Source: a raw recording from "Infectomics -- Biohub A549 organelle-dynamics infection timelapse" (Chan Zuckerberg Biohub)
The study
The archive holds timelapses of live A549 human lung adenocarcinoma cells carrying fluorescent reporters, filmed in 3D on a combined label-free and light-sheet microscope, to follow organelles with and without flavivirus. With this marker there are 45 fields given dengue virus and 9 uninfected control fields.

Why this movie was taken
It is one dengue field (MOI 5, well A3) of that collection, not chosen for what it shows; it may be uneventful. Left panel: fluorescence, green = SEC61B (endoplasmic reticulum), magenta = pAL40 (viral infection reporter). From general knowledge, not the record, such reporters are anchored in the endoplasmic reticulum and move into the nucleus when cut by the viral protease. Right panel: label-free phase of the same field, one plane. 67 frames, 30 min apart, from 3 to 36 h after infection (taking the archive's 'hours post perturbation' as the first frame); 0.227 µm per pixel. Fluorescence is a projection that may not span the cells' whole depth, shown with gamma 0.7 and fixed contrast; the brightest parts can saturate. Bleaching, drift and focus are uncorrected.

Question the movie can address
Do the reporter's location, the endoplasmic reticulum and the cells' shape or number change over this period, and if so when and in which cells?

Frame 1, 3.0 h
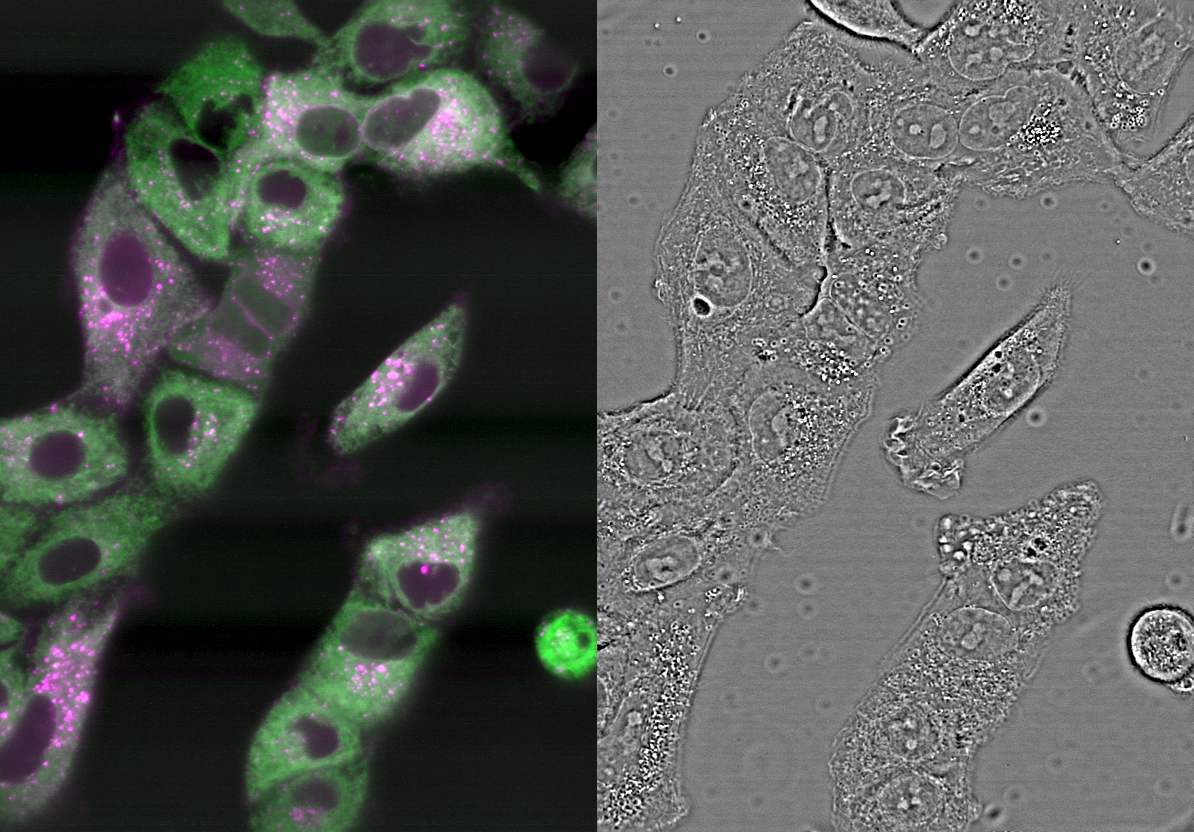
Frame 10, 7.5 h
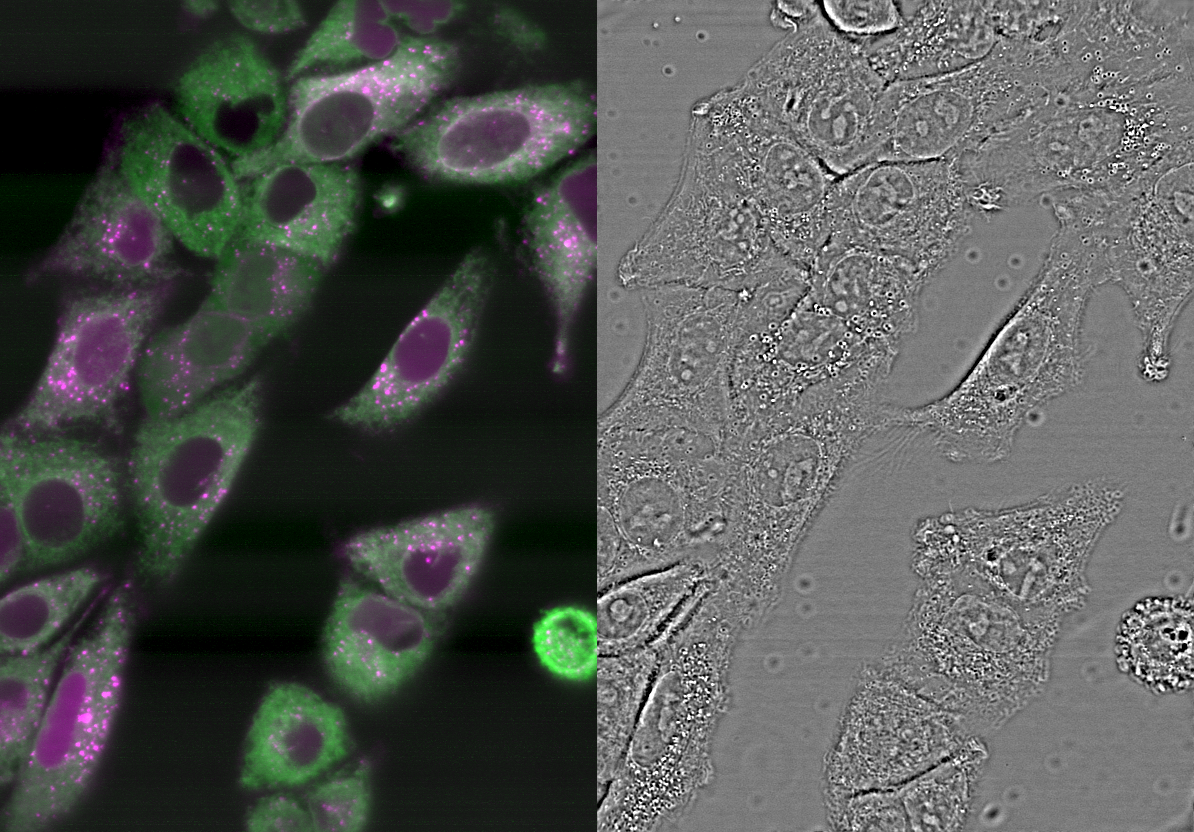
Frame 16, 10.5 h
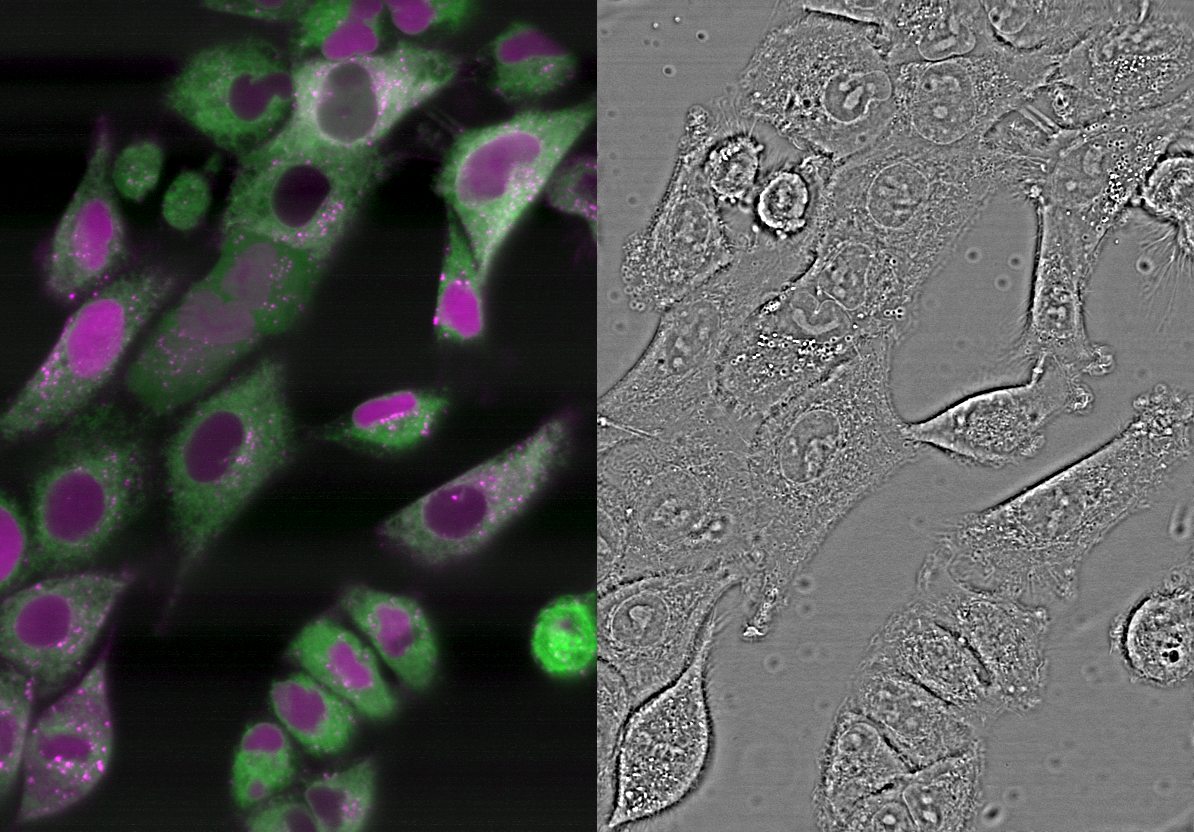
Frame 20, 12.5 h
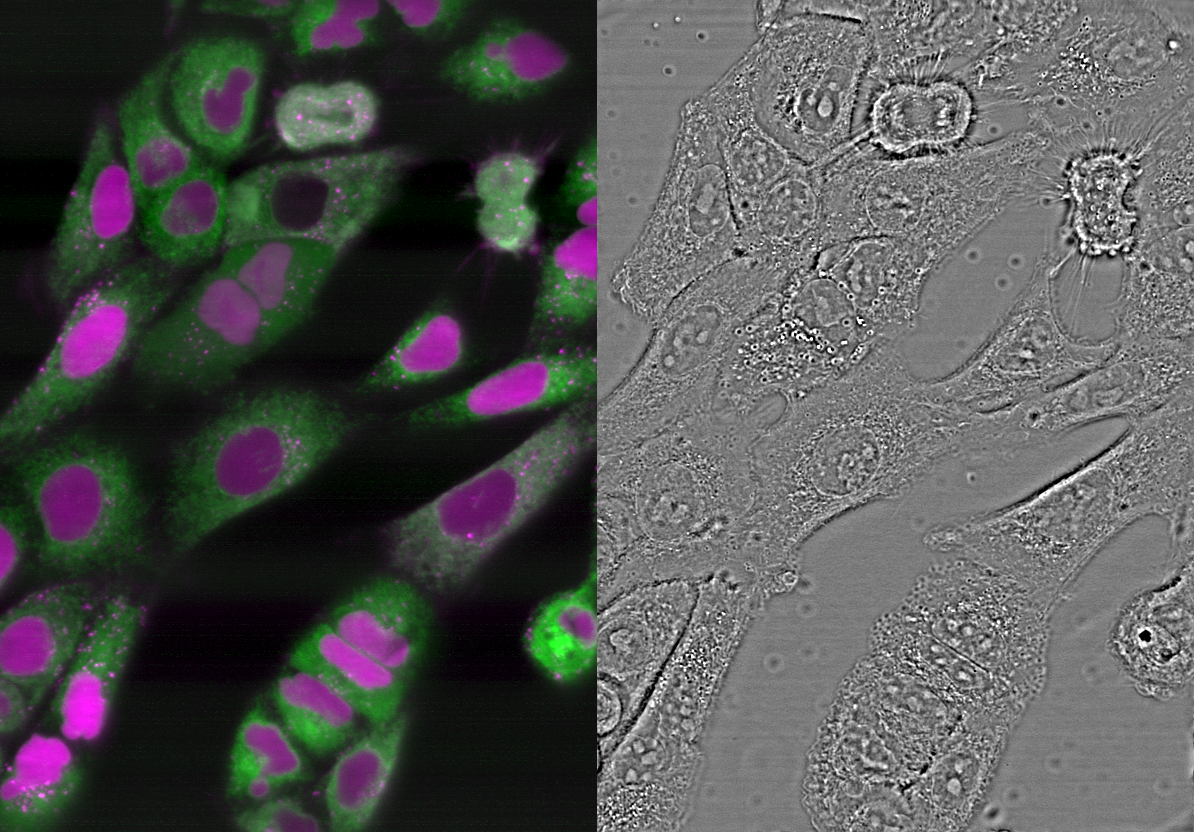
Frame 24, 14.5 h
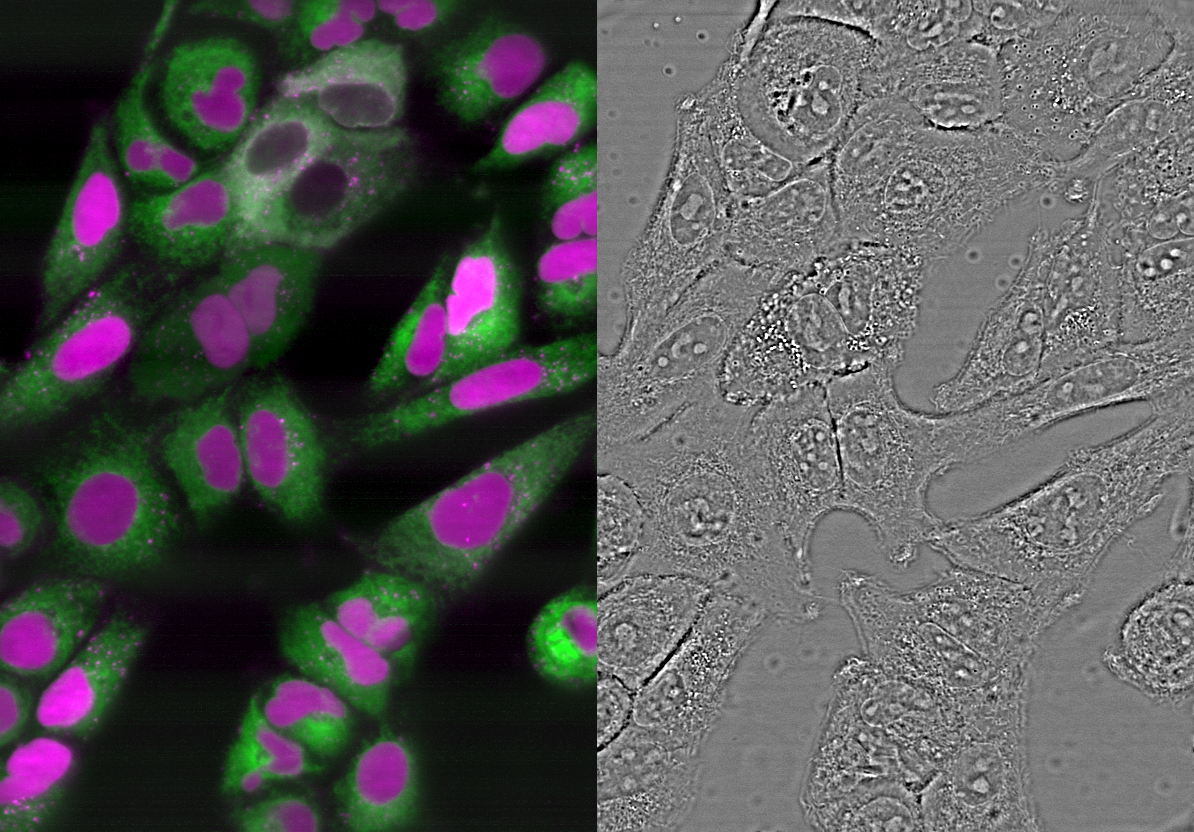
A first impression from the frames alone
Twin-like neighbours, possibly sisters, take opposite reporter fates and divide almost together. Seen: at 3 h the two cells touch, with nuclei close together and similarly bright pAL40 and SEC61B. Both enter division at about 12-12.5 h. By 12 h one nucleus is above its cytoplasm and the other well below, and after division their daughters keep these opposite states. Inference: the shared brightness and near-synchronous mitosis suggest they are sisters born before the movie. If so, similar expression, age and cell-cycle stage did not set the outcome. A chance difference in virus entry or early replication would then be likelier than a heritable resistance or a reporter-level artefact. The dark state still passes to both daughters through an open mitosis.

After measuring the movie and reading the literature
Neighbouring lookalike cells end with opposite infection signals
In one pair of touching, reporter-rich lung cells in a dengue-treated dish, both divided in the same half-hour frame but only one family moved the infection reporter into its nuclei; whether the two were sisters cannot be tested, and ordinary patchy infection would explain it.

Three decisive tests could not be run: there are no frames before 3 h to show kinship, no viral stain to show infection, and no null was computed for chance synchrony. What remains is one pair.

The pAL40 reporter is held in the endoplasmic reticulum until, by the usual design, the dengue protease frees it to enter the nucleus. At 3 h two cells at the top of the field touch, both rich in reporter. The right nucleus starts to fill at about 7 h and passes a nuclear/perinuclear ratio of 1 at 10.5 h, before division. The left stays at 0.3-0.5. Both divide in the same frame, 12.5 h, and 4 of 4 daughters keep the parental state. The left daughters show no nuclear accumulation by 36 h beyond that of control cells. The projection can add overlying reticulum and could hide a weak signal, but cannot make opposite fates in the same frames.

The 'twin' reading is weak. Reporter and SEC61B levels rank only 25th most similar of 120 pairs, and the right cell has refractile granules that the left lacks, in a single phase plane. In A4, two cells that were apart at 3 h came together and divided about 1 h apart. Against this, a lookalike control pair also divided about 1 h apart. Sisterhood is about even odds.

A4 is a partial repeat: one family filled hours before the other, but both filled. The late A4 sisters were similar at 12.5 h (0.76/0.56), yet later differed by hours (1.33/0.76 at 14.5 h; 6.75/1.43 at 17.5 h). This speaks against strict concordance between sisters and shows how much timing can vary after a shared birth. A permanent split like the one here was found in 0 of 4 other dengue movies.

The likeliest reading is that the left lineage escaped productive infection. About 40% of A549 cells given dengue at MOI 10 were uninfected in published work, and two cells exposed separately, sisters or not, can differ. No memory through mitosis is needed if the mother was uninfected. Clustered dark founders, here and in B3, leave local or clonal protection open, but the lower neighbour and the B3 cells carry more SEC61B-relative nuclear reporter than controls, so they may not be clean negatives.

Sensor timing matches a published dengue reporter, and variable single-cell outcome is well known. What is new is one documented pair. Its cause is untested; settling it needs imaging from before infection, many pairs and an endpoint stain.

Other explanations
1. L infected but delayed or with weak protease activity. For: A4 shows sisters and neighbours differing by hours, then filling. Against: L daughters stay within control range at 36 h. About 10%.
2. Local, clonal or interferon-related protection. For: dark-looking founders adjacent in A3 and B3. Against: only 4 founders, and T and the B3 cells are not clean negatives: B3 cells have SEC61B-relative nuclear excess 1.56-3.43 versus 0.85-1.86 in controls. No interferon marker. About 10%.
3. Sensor failure in L. Cannot be excluded without stain. Weak evidence against: perinuclear SEC61B late is 0.12-0.25 in L daughters versus 0.43 in R2, though cell shape and bleaching also affect this. About 5%.
4. L and R unrelated. About 50%. For: two A4 cells apart at 3 h came together and divided about 1 h apart, although their kinship is also unknown; middling similarity; different granules. For kinship instead: contact at 3 h, same-frame division, both reporter-rich; a lookalike control pair divided about 1 h apart.
5. Imaging artefact. Drift, bleaching, repeated frames and the display cannot give opposite fates in the same frames. The projection adds reticulum above or below the nucleus and may miss depth, so it could hide a weak nuclear signal in L or create its baseline of 0.3-0.5, but could not produce R's rise with flat nuclear SEC61B. The phase is one plane, so the granule difference could be partly focal.

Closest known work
Nearest: PMC4697809 (opened): live A549 cells with dengue reporter virus; infected, protected and still-susceptible cells coexist, about 40% uninfected at MOI 10. It explains dark cells; no sister-pair test in the passages read. Left as new: one documented neighbouring pair with similar reporter and same-frame division but opposite outcome.
PMC9640912 (opened): reticulum-anchored, protease-cut dengue reporter in live U2OS cells; nuclear signal from about 8 h, half-maximum about 14 h, mock flat. Same sensor principle and timing; lineage not treated in the passages read.
PMC5676043 (opened): HSV-1 single-cell movies; outcome about 60% predictable from cell-cycle position, density and motility; 70% of dividing cells showed no additional viral expression after mitosis. Same question, different virus; no pre-infection sister test in the passages read.
PMC4673863 (not opened; abstract): influenza variability between cells.
PMC3265471 (not opened; abstract): stochastic interferon-beta expression.

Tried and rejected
Automatic nuclear masks sometimes included crescents outside the nucleus (a check overlay); later points used small hand-placed discs, open to placement error. N/C alone misleads late, since controls also reach 0.8-1.0, so nuclear reporter and its ratio to SEC61B were used too. The A4 frame 12 disc on B1 (1.51) is unreliable: the cell had just divided. B1 and B2 identities were not kept after frame 20. Reporter similarity did not decide kinship. A null for synchronous division was not run: many cells divided in the first 11 h and the pair was picked because it looked synchronous. Literature searches showed no direct sister-cell test of dengue infection; this is not proof of absence.

